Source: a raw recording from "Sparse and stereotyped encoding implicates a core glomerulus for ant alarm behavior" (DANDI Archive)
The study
The authors image odour-evoked calcium responses in the antennal lobe, the brain's first smell centre, of living clonal raider ants (Ooceraea biroi). They ask how alarm pheromones and general odorants are represented across glomeruli, and how alike this is between individuals.

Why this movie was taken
It is one of many recordings, from the general odorant experiment; the collection also covers alarm pheromones and a paraffin oil control. This one was not chosen for what it shows and may be uneventful. A 60-day-old transgenic female worker expresses GCaMP6s (brighter when calcium rises) in olfactory sensory neurons, whose axons end in the glomeruli. Ethanol (48%) is given from 2.3 to 7.3 s. Right antennal lobe; up is lateral, right is anterior, though the picture may be rotated or mirrored. Left panel: fluorescence, dim planes brightened. Right panel: rise over the first two volumes, black 0% or less, white +150%; falls are not shown. Both are maximum projections of 8 of 33 planes (35-140 µm deep, 15 µm apart), so depth is lost. There are 40 volumes, about 1.2 s apart, 0 to 47.18 s; 0.385 µm per pixel. Sideways shifts were corrected, depth drift and bleaching were not; movement can cause speckle, patches or bright edges on the right.

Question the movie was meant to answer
Does fluorescence in the antennal lobe change around the ethanol stimulus, and if so where, when and for how long?

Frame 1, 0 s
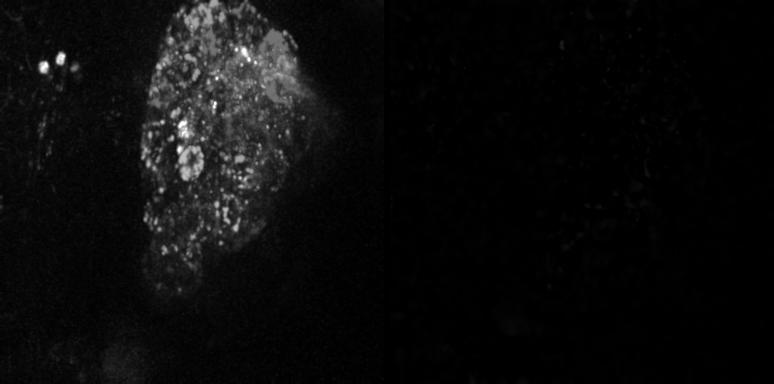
The olfactory sensory neurons of this ant have their cell bodies in the antenna and send axons to the antennal lobe, where they end in glomeruli. In insects generally, axons from neurons sharing a receptor converge on the same glomerulus, so an odour's identity is carried by which glomeruli become active; clonal raider ants have around 500. When odorant opens receptor channels, spikes reach the terminals, calcium enters to drive transmitter release, and GCaMP6s brightens. The experiment will test whether ethanol does this, and in which glomeruli.

At 0 s the odour has not been given and the terminals are at rest. The lobe is already outlined by resting GCaMP6s, its axon endings forming densely packed clumps, including one glomerulus with a bright, lobed rim around a dimmer core. The smoother, fan-like zone at the anterior edge is probably where the antennal nerve brings axons in. Such brightness mixes reporter amount with resting calcium, so brighter glomeruli need not be more active. A few bright bodies outside the lobe are possibly other expressing cells. The rise map is almost empty, as expected because this volume is part of its own baseline; its faint flecks are best read as noise or slight movement.

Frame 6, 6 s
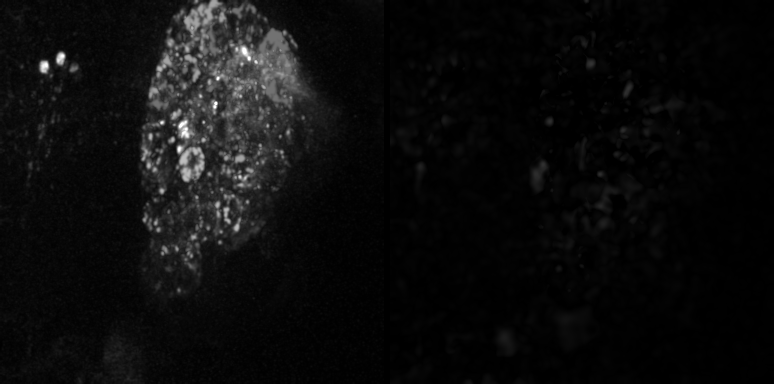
About 4 s into the ethanol pulse, the sensory terminals show no strong, clearly glomerular calcium response. The lobed glomerulus and the other bright endings keep nearly the same brightness and shape as before the odour, so most axons visible here are either not recruited or change too little to stand out.

The rise map does become busier once ethanol is on. Weak streaks appear in the middle and medial lobe by 4 s and shift between volumes. At 6 s a more compact weak patch appears at the posterior edge, beside the lobed glomerulus. It could be the start of calcium entry into a few ethanol-sensitive terminals, but it has been seen in only one volume. Similar faint rises lie outside the lobe, where the fine posterior processes also look slightly different, so small depth movement probably explains much of this pattern. A real response should stay in the same glomerulus over the next volumes, then fade after 7.3 s.

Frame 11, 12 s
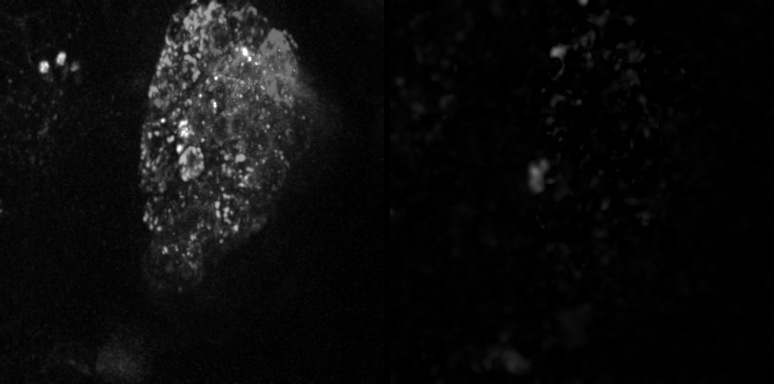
A small group of sensory terminals at the posterior edge of the lobe, beside the lobed glomerulus, now shows a convincing calcium response. The weak patch seen at 6 s strengthens in the same place and shape, is brightest around 8 s, just after the odour ends, then slowly fades and is still visible at 12 s. This persistence means the patch is probably one glomerulus, or a few adjoining ones, whose receptors detect ethanol, rather than the movement suspected earlier. The tail could reflect slow GCaMP6s decay, lingering ethanol or continued firing; this recording cannot separate them.

A tiny spot just lateral to it rises and falls faster, and is lost by 11 s, so it may be a second, briefer response. The rest of the lobe stays largely unrecruited, consistent with a sparse code. Crescent-shaped rises farther lateral vanish at 10 s and return, and fine processes outside the lobe also flicker, which fits movement better than odour-driven calcium.

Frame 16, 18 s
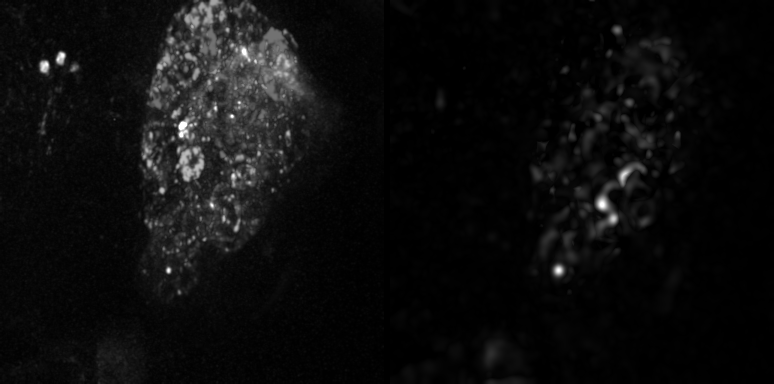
The posterior terminals that responded to ethanol continue to recover: their patch keeps its place and shape but fades gradually from 12 to 17 s, from about 44% to 28% above baseline some 10 s after the odour ended. This slow return fits calcium being cleared from the terminals while GCaMP6s releases it, though lingering ethanol is still possible.

At 18 s the tissue itself probably shifts in depth, rather than the lobe becoming active. Within one volume the resting endings are rearranged: the smooth anterior zone turns granular, a bright point appears at the medial tip, and processes outside the lobe sharpen. The map fills with crescents and spots, as expected when different structures are compared with the baseline, and about as many places darken as brighten. Muscle contraction or fluid movement in the head could cause this. A paired spot in the medial half, present from 13 s, lies where the strongest rises now appear, so it may be early drift, although a late response is not excluded. The ethanol patch is harder to pick out among these rises but is only slightly dimmer than at 17 s, so its recovery probably continues without a sudden drop.

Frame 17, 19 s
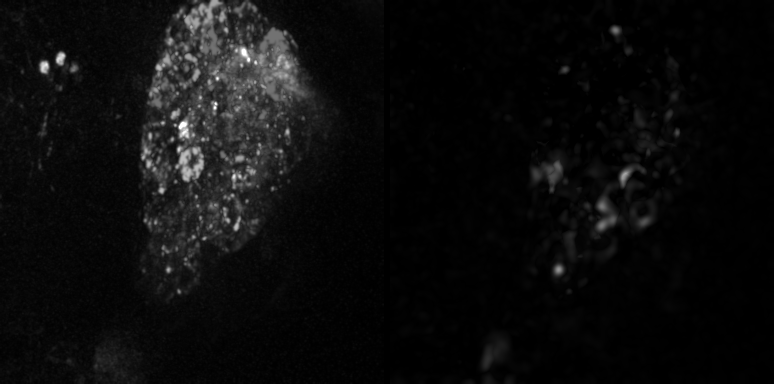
A second group of sensory terminals begins to brighten about 12 s after the odour ended, while the ethanol-responsive terminals keep a weak, fading rise. The new rise lies roughly 7 µm anterior to the ethanol patch, between it and the lobed glomerulus, where resting fluorescence was dim. Its terminals were near baseline at 17 s and are about 40% above it now. The two rises touch but occupy different places, so this is probably a neighbouring glomerulus rather than the first one returning. Calcium entry is plausible, but the rise starts during a displacement, so a glomerulus moving into view is not excluded.

The antennal lobe is probably settling back toward its earlier depth. Over about 1.2 s most of the scattered rises fade and the bright point at the medial tip dims. The return is incomplete: in the medial half the crescent persists, the paired spots weaken and change shape, and a ring with a dim centre stands out. Such rim-like shapes fit glomerular borders slightly off their baseline position better than terminals filling with calcium. The unevenness suggests that the tissue deformed rather than moved as one rigid block.

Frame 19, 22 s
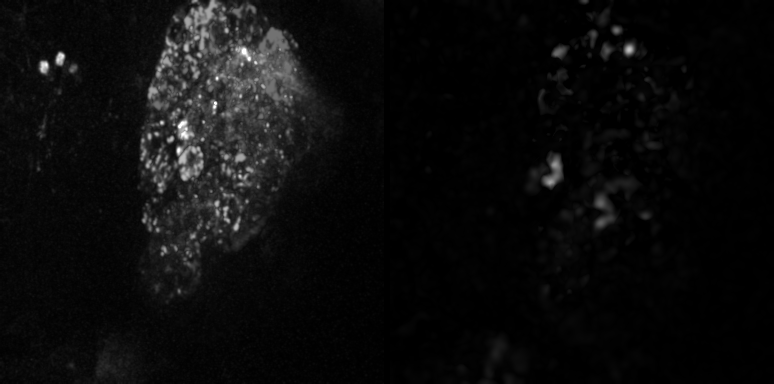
The second group of terminals brightens strongly at 21 s, reaching about 70% above baseline some 13 s after the odour ended. The ethanol-responsive terminals just posterior to it keep fading, to about 20%. Most scattered rises have faded by then, including the crescent and ring in the medial half, so the lobe is close to its baseline position. In the resting fluorescence a cluster of bright grains emerges at the new site while the neighbouring endings and the lobed glomerulus look unchanged. A change so local fits fresh calcium entry better than tissue movement. It could be a delayed response, lingering ethanol reaching other receptors, or spontaneous firing.

At 22 s this patch stays bright, though somewhat dimmer, and becomes hook-shaped as the tissue probably shifts again. Resting endings along the posterior and lateral edges are rearranged, the medial tip changes, and new spots and crescents appear laterally. This pattern fits uneven deformation better than many glomeruli responding together so late. The paired medial spots weaken at 21 s and strengthen at 22 s; varying with these shifts, they are more likely displacement than a late odour response.

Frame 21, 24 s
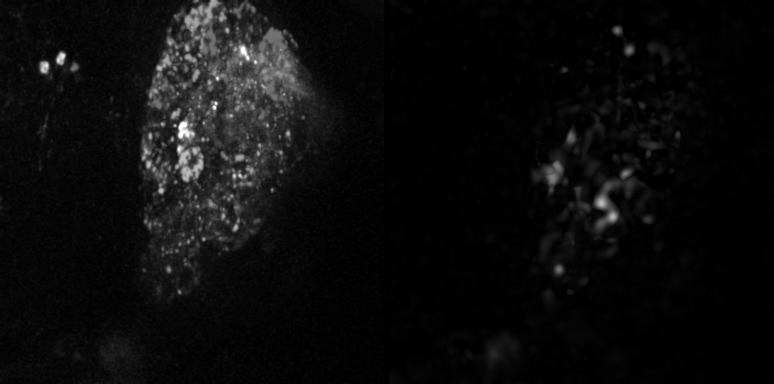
The medial half of the lobe is probably being displaced again, while its terminals show no clear new odour response. At 23 s the paired medial spots join into a winding band, with a curved arc beside it that partly encloses a dim centre. By 24 s the arc has faded, but the band persists. These outlines look more like glomerular borders off their baseline position than terminals filling with calcium. Resting endings along the medial edge rearrange at the same time, and a bright point returns at the medial tip, much as at 18 s. Most lateral rises fade as these medial ones grow, so the lobe may be tilting or flexing. Because the band stays in one place, late calcium entry there cannot be ruled out.

The late-brightening terminals beside the lobed glomerulus stay about 50% above baseline through both volumes, but their patch loses its hook for a more irregular shape by 24 s. Their calcium is probably still raised, with movement altering which part is in view. The original ethanol-responsive terminals, just posterior, are down to a faint rise, so the two groups follow different time courses.

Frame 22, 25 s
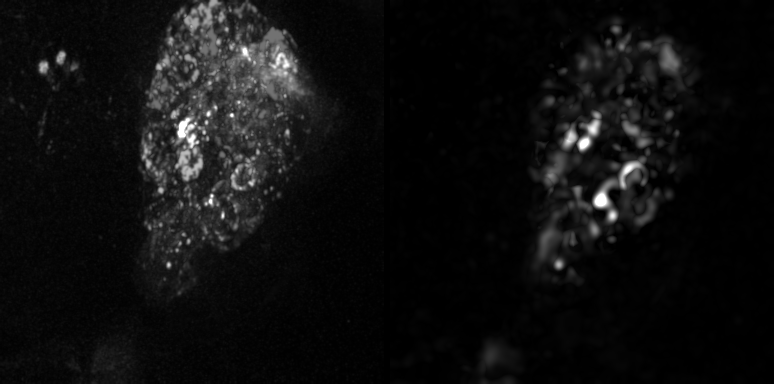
The antennal lobe is probably displaced again, as at 18 s, with new glomerular cross-sections coming into focus rather than many glomeruli responding some 18 s after the odour ended. Within one volume, rings with dim centres appear in the resting fluorescence of the medial half, the lateral lobe and the once smooth anterior zone. The medial arc in the rise map follows the rim of one such ring, supporting the earlier reading of these curves as displaced borders. In honeybees, stained sensory axons branch mainly in the outer region of each glomerulus (PMC4148592); a similar arrangement here would explain why sections through labelled terminals look like rings.

The late-brightening patch becomes a little fainter and more diffuse, while stronger spots appear just lateral to the lobed glomerulus, where its bright neighbouring endings have changed shape. Those spots lie about 10 µm from the site of the brief early rise, which stays dark, so they do not repeat it. They are most likely displaced endings, though calcium entry is not excluded. The patch's small loss cannot be read as recovery.

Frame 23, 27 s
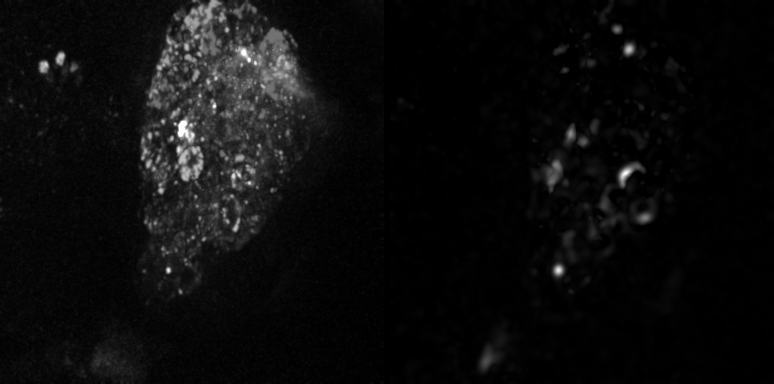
The antennal lobe probably settles back toward its baseline depth, as at 19 s, and the late-brightening terminals return as a more compact patch beside the lobed glomerulus. That glomerulus regains its clear lobed rim and the anterior zone looks smoother again, so the patch's diffuse look at 25 s was probably displacement. These terminals remain about 35% above baseline, dimmer than at 21 s, which could be falling calcium or an incomplete return. The ethanol-responsive terminals just posterior have almost reached baseline, some 19 s after the odour ended.

The medial band and the strong spots lateral to the lobed glomerulus lose most of their signal within one volume. The early ethanol response took several seconds to fade, so this abrupt, shared loss fits borders moving out of place better than calcium being cleared, and weakens the case for late responses there.

The return is again uneven. A medial arc remains, a neighbouring ring brightens along one side, and isolated points stand out at the medial tip and laterally. These are probably glomerular rims and bright endings still off position.

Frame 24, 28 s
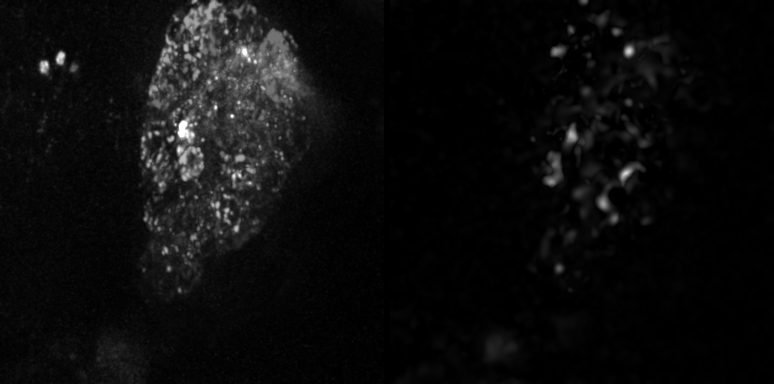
The antennal lobe has probably shifted in depth again, so its terminals are sampled at a new level rather than newly driven by odour about 21 s after ethanol ended. Within one volume, the ring-like glomerular outlines in the resting fluorescence of the medial half give way to clustered bright grains, and the medial tip point dims. In the rise map the neighbouring ring fades while the paired medial spots return along a dark, rounded gap, as a displaced border would. Faint rises also spread through the lateral and anterior lobe.

The late-brightening terminals stay above baseline, but their patch turns hook-shaped, as it did at 22 s when the paired spots also strengthened. This recurring combination suggests that the lobe revisits a similar position, and that the hook reflects which part of the glomerulus is in view. Calcium there is probably still raised, but its level cannot be judged from this volume. The ethanol-responsive terminals, posterior to it, show no more than a faint rise. The medial arc and the spot just lateral to the patch persist, so a late calcium rise in either is not fully excluded.

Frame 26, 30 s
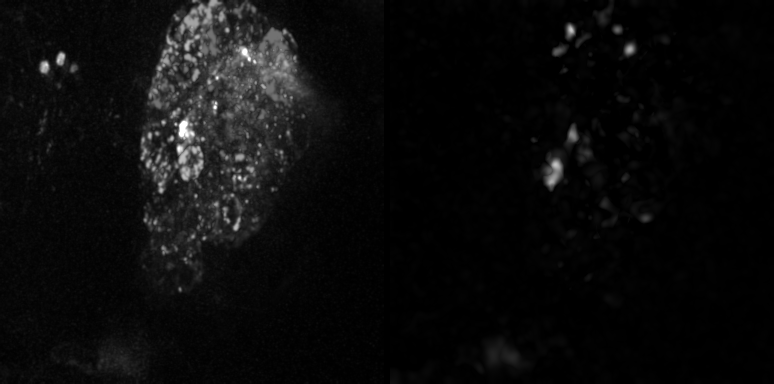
The late-brightening terminals stand out again, about 22 s after the odour ended, as much of the antennal lobe probably returns toward its baseline depth. Their patch loses its hook by 29 s and is compact and brighter at 30 s, back near 70% above baseline, while rises through the middle and medial lobe fade. This contrast supports calcium still raised in these terminals; the dimmer volumes since 21 s were at least partly displacement, though fresh entry is possible. The ethanol-responsive terminals just posterior stay near baseline, so their response is essentially over and does not share this brightening.

The medial arc and paired spots dim at 29 s and almost vanish by 30 s, as ring-like glomerular outlines return in the resting fluorescence nearby. This further weakens the case for a late response there. Far lateral spots fade at 29 s and return at 30 s, so that region is probably still moving. The spot just lateral to the patch persists, slightly weaker; lasting calcium or residual displacement could explain it.

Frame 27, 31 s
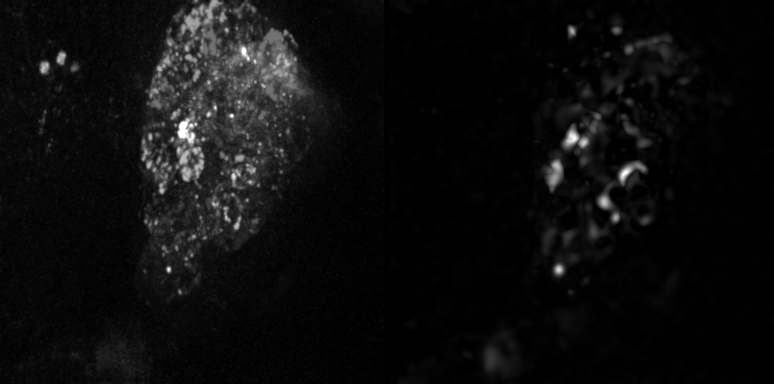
The antennal lobe has probably been displaced again, so the new rises are unlikely to mean that more terminals responded about 24 s after ethanol ended. Within one volume the medial arc, the paired spots and the medial tip point all return together, while resting endings in the medial half rearrange and a fine process outside the lobe becomes clearer. Similar patterns came at 18 s and 24-25 s and then receded, which fits a repeated movement, possibly muscle contraction or haemolymph pumping. With volumes 1.2 s apart, its true rhythm cannot be judged.

The late-brightening terminals keep their compact shape and their brightness, about 70% above baseline, through this shift, which favours raised calcium there over displacement. The original ethanol-responsive terminals beside them stay at baseline. The spot just lateral to the bright patch strengthens and gains a close neighbour, as the bright endings lateral to the lobed glomerulus change shape. Displacement of these endings is the likelier cause, though calcium entry is not excluded.

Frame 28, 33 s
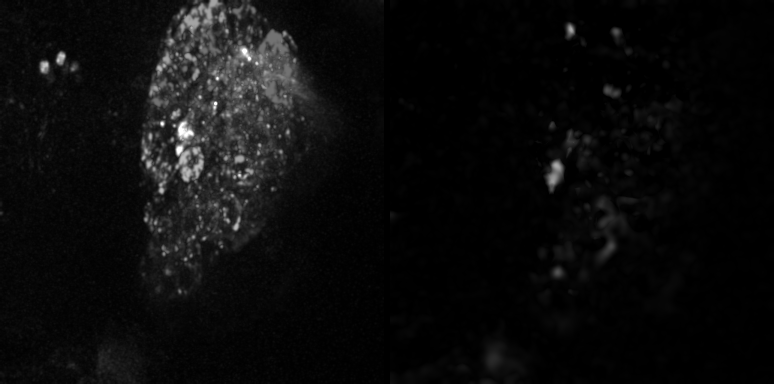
The late-brightening terminals are now the strongest rise within the antennal lobe, about 25 s after the odour ended, as the lobe probably settles back near its baseline depth. The medial arc and paired spots vanish within one volume, leaving a faint winding band, while the lobed glomerulus regains its crisp rim and the anterior zone looks smoother. The strong spots just lateral to the patch collapse to a faint trace too, so they were mostly displacement, although the endings there remain brighter at rest than at the start.

The patch itself keeps nearly the same shape and brightness through this change, which sets it apart from those structures. The ethanol-responsive terminals just posterior show no rise, having returned to baseline. GCaMP6s usually releases calcium within a few seconds, so the reporter's slowness alone is unlikely to hold the late rise for 12 s. Continued firing of these sensory neurons is plausible, driven by lingering ethanol or arising spontaneously, but slow depth drift could add to it. A faint new pair of spots farther lateral appears only in this volume and may be residual movement.

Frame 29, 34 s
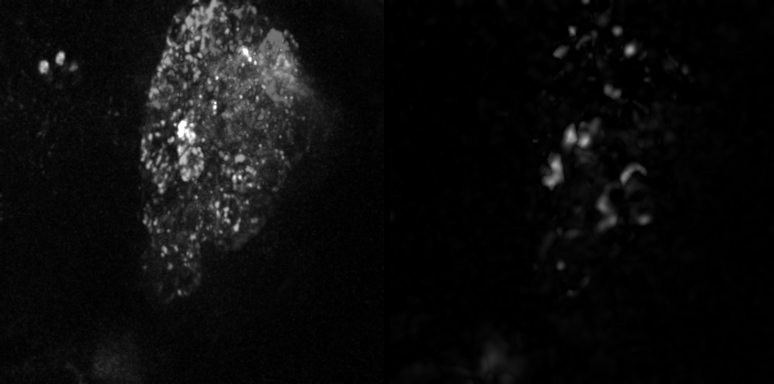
The antennal lobe has probably been displaced again, rather than new terminals joining an ethanol response about 27 s after the odour ended. Within one volume the medial arc returns, the winding band beside it sharpens around dim gaps, and a strong pair of spots reappears just lateral to the late-brightening patch. Resting endings rearrange at the same time: the lobed glomerulus loses its crisp rim, the anterior zone turns grainier and the medial tip shows a curved outline.

The late-brightening terminals remain clearly above baseline, but their patch becomes hook-shaped, as at 22 s and 28 s. That third recurrence supports the hook being a different section through the same glomerulus, so its level cannot be compared directly with 33 s. The original ethanol site, just posterior, stays near baseline even while its neighbours shift.

The faint pair of spots farther lateral, which I described as possible residual movement, persists with little change through this shift. A small late calcium rise there is possible, but slow depth drift could also produce it.

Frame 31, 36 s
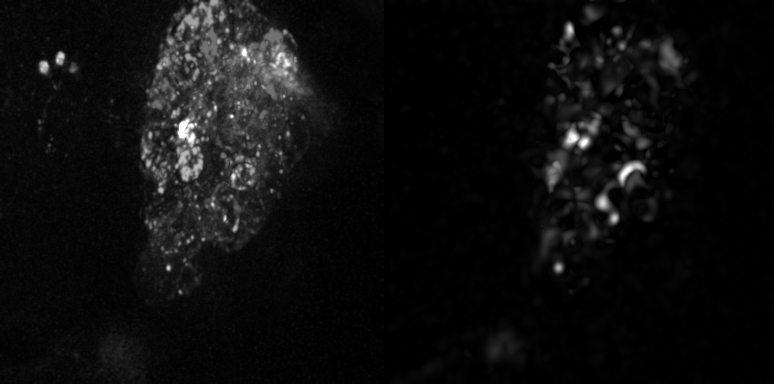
The antennal lobe probably returns near its baseline depth at 35 s and is then displaced strongly at 36 s, so the widespread late rises are unlikely to be an ethanol response. At 35 s the medial arc, the winding band and the spots just lateral to the late-brightening patch nearly vanish. The late-brightening terminals lose their hook and stand out as a compact patch, still about 65% above baseline. They have now stayed bright for some 15 s in every return to this position, which favours raised calcium, although slow depth drift could contribute. The ethanol-responsive terminals beside them show no rise.

One volume later the arc, paired spots and medial tip point return strongly. Ring-like glomerular outlines appear in the resting fluorescence, bright endings emerge in the smooth anterior zone, and a fine process outside the lobe comes into view. The late patch turns more diffuse, as at 25 s, and loses its brightest core, so this change cannot be read as recovery.

The far lateral pair persists at 35 s, keeping a small local calcium rise possible, but is lost among the displaced borders at 36 s.

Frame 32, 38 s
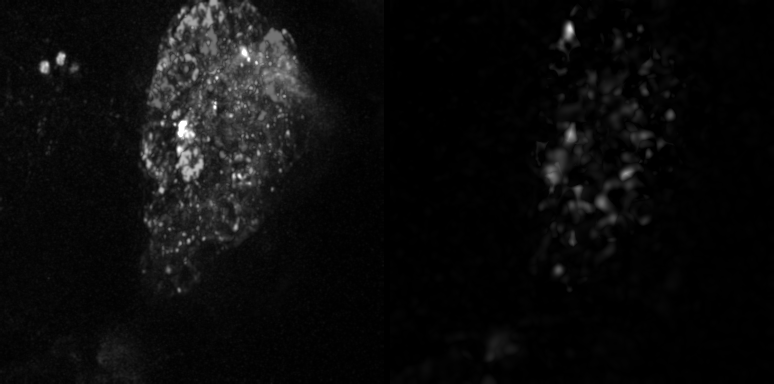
The antennal lobe probably relaxes partway back from its strong displacement, about 30 s after the odour ended. Within one volume the medial arc shrinks to a short bar, the paired spots dim, and only one weaker spot remains just lateral to the late-brightening patch. The broad rise at the anterior edge also vanishes as the resting endings there become smooth again, so it was probably displaced tissue rather than a late response.

The return is incomplete: clustered grains, not the baseline pattern, replace the ring-like outlines in the medial half, and weak rises remain scattered across the lobe. The late-brightening terminals dim a little, to less than 50% above baseline, and their patch stays diffuse on its lateral side. Calcium there may be starting to fall, but displacement still blurs the measure. The ethanol-responsive terminals show only a trace above baseline. A spot near the far lateral edge stays bright through the shift. Local calcium or slow depth drift could explain it, but it has no clear link to ethanol.

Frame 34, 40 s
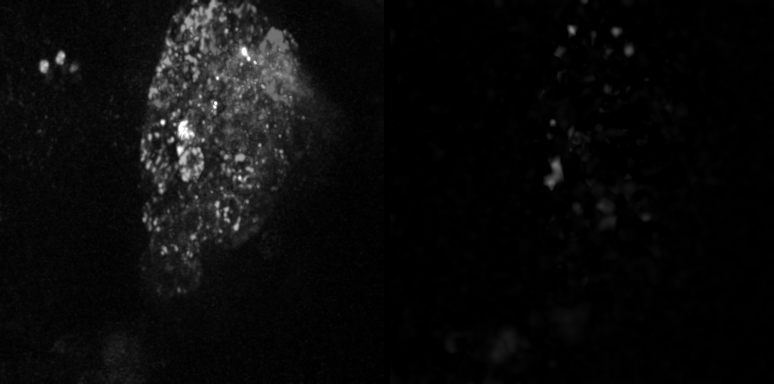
The antennal lobe probably finishes relaxing toward its baseline depth, leaving the late-brightening terminals as its strongest rise about 33 s after the odour ended. They tighten into a compact, elongated patch at 39 s and remain clear, though slightly bent, at 40 s as most other rises collapse. The lobed glomerulus regains its crisp rim. Their rise is now about 35%, roughly half that at 35 s when the lobe lay close to this position, so calcium is probably falling. Bleaching would also dim them, and so cannot explain why they remain above baseline. This signal is not a tail of the ethanol response: that occurred in the terminals just posterior, which are at baseline.

The return is uneven: the medial arc and winding band strengthen at 39 s, then shrink to faint blots within one volume, again more like displaced borders than calcium being cleared. The far lateral spot, which I had considered possible local calcium, also dims sharply at 40 s, making displacement likelier. Small lateral and anterior spots appear at 40 s and are probably residual misalignment.

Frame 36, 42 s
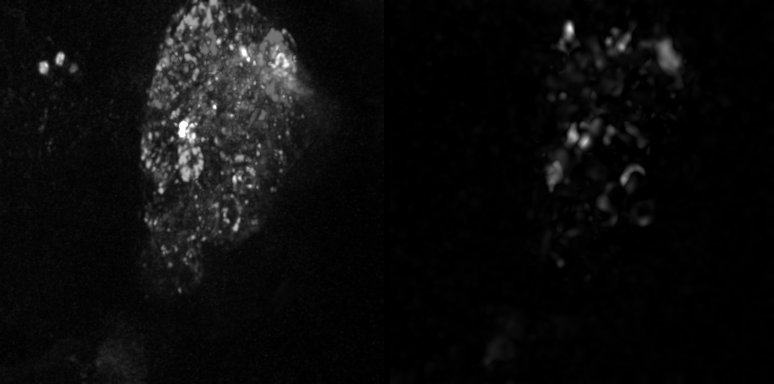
The antennal lobe stays near its baseline depth at 41 s and is then probably displaced strongly at 42 s, much as at 36 s, so the sudden spread of rises about 35 s after the odour ended is unlikely to be a new ethanol response. Within one volume bright endings emerge in the smooth anterior zone and produce a broad rise there. At the same time the medial arc, a neighbouring ring and the strong pair just lateral to the late-brightening patch return, and ring-like outlines replace grains in the medial half. The same structures reappearing together fits repeated movement.

The late-brightening terminals keep their shape and brightness from 40 to 41 s, about 35% above baseline. At 42 s their patch broadens and becomes more diffuse and its total signal rises somewhat; arriving with the displacement, this is probably a different section through them rather than fresh calcium. The ethanol-responsive terminals beside them stay at baseline through the shift.

The small lateral and anterior spots I described at 40 s persist at 41 s, so they may reflect slower drift or weak local calcium.

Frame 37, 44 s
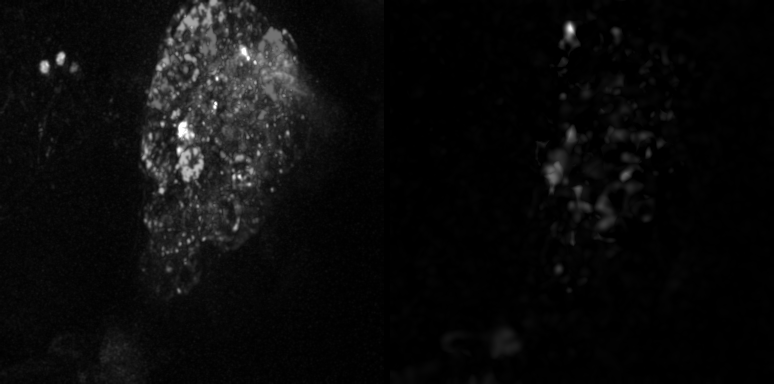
The antennal lobe probably relaxes partway from its strong displacement about 36 s after the odour ended. Within one volume the anterior zone becomes smooth and its broad rise vanishes, the medial arc shrinks to a short bar, and only the weaker member of a spot pair remains just lateral to the late-brightening patch. Nearly the same sequence followed the displacement at 36 s, which supports repeated movement over late odour responses.

The return is incomplete. The winding band persists, and new weak rises appear between it and the patch, where resting endings now line up as a row of points; these are probably displaced terminals. The late-brightening terminals form a broad patch about as bright as at 42 s, still drawn out by the displacement. They remain above baseline, but how much is calcium and how much position cannot be told from this volume. The ethanol-responsive terminals just posterior show almost no rise. The far lateral spot persists with little change, without a clear link to ethanol.

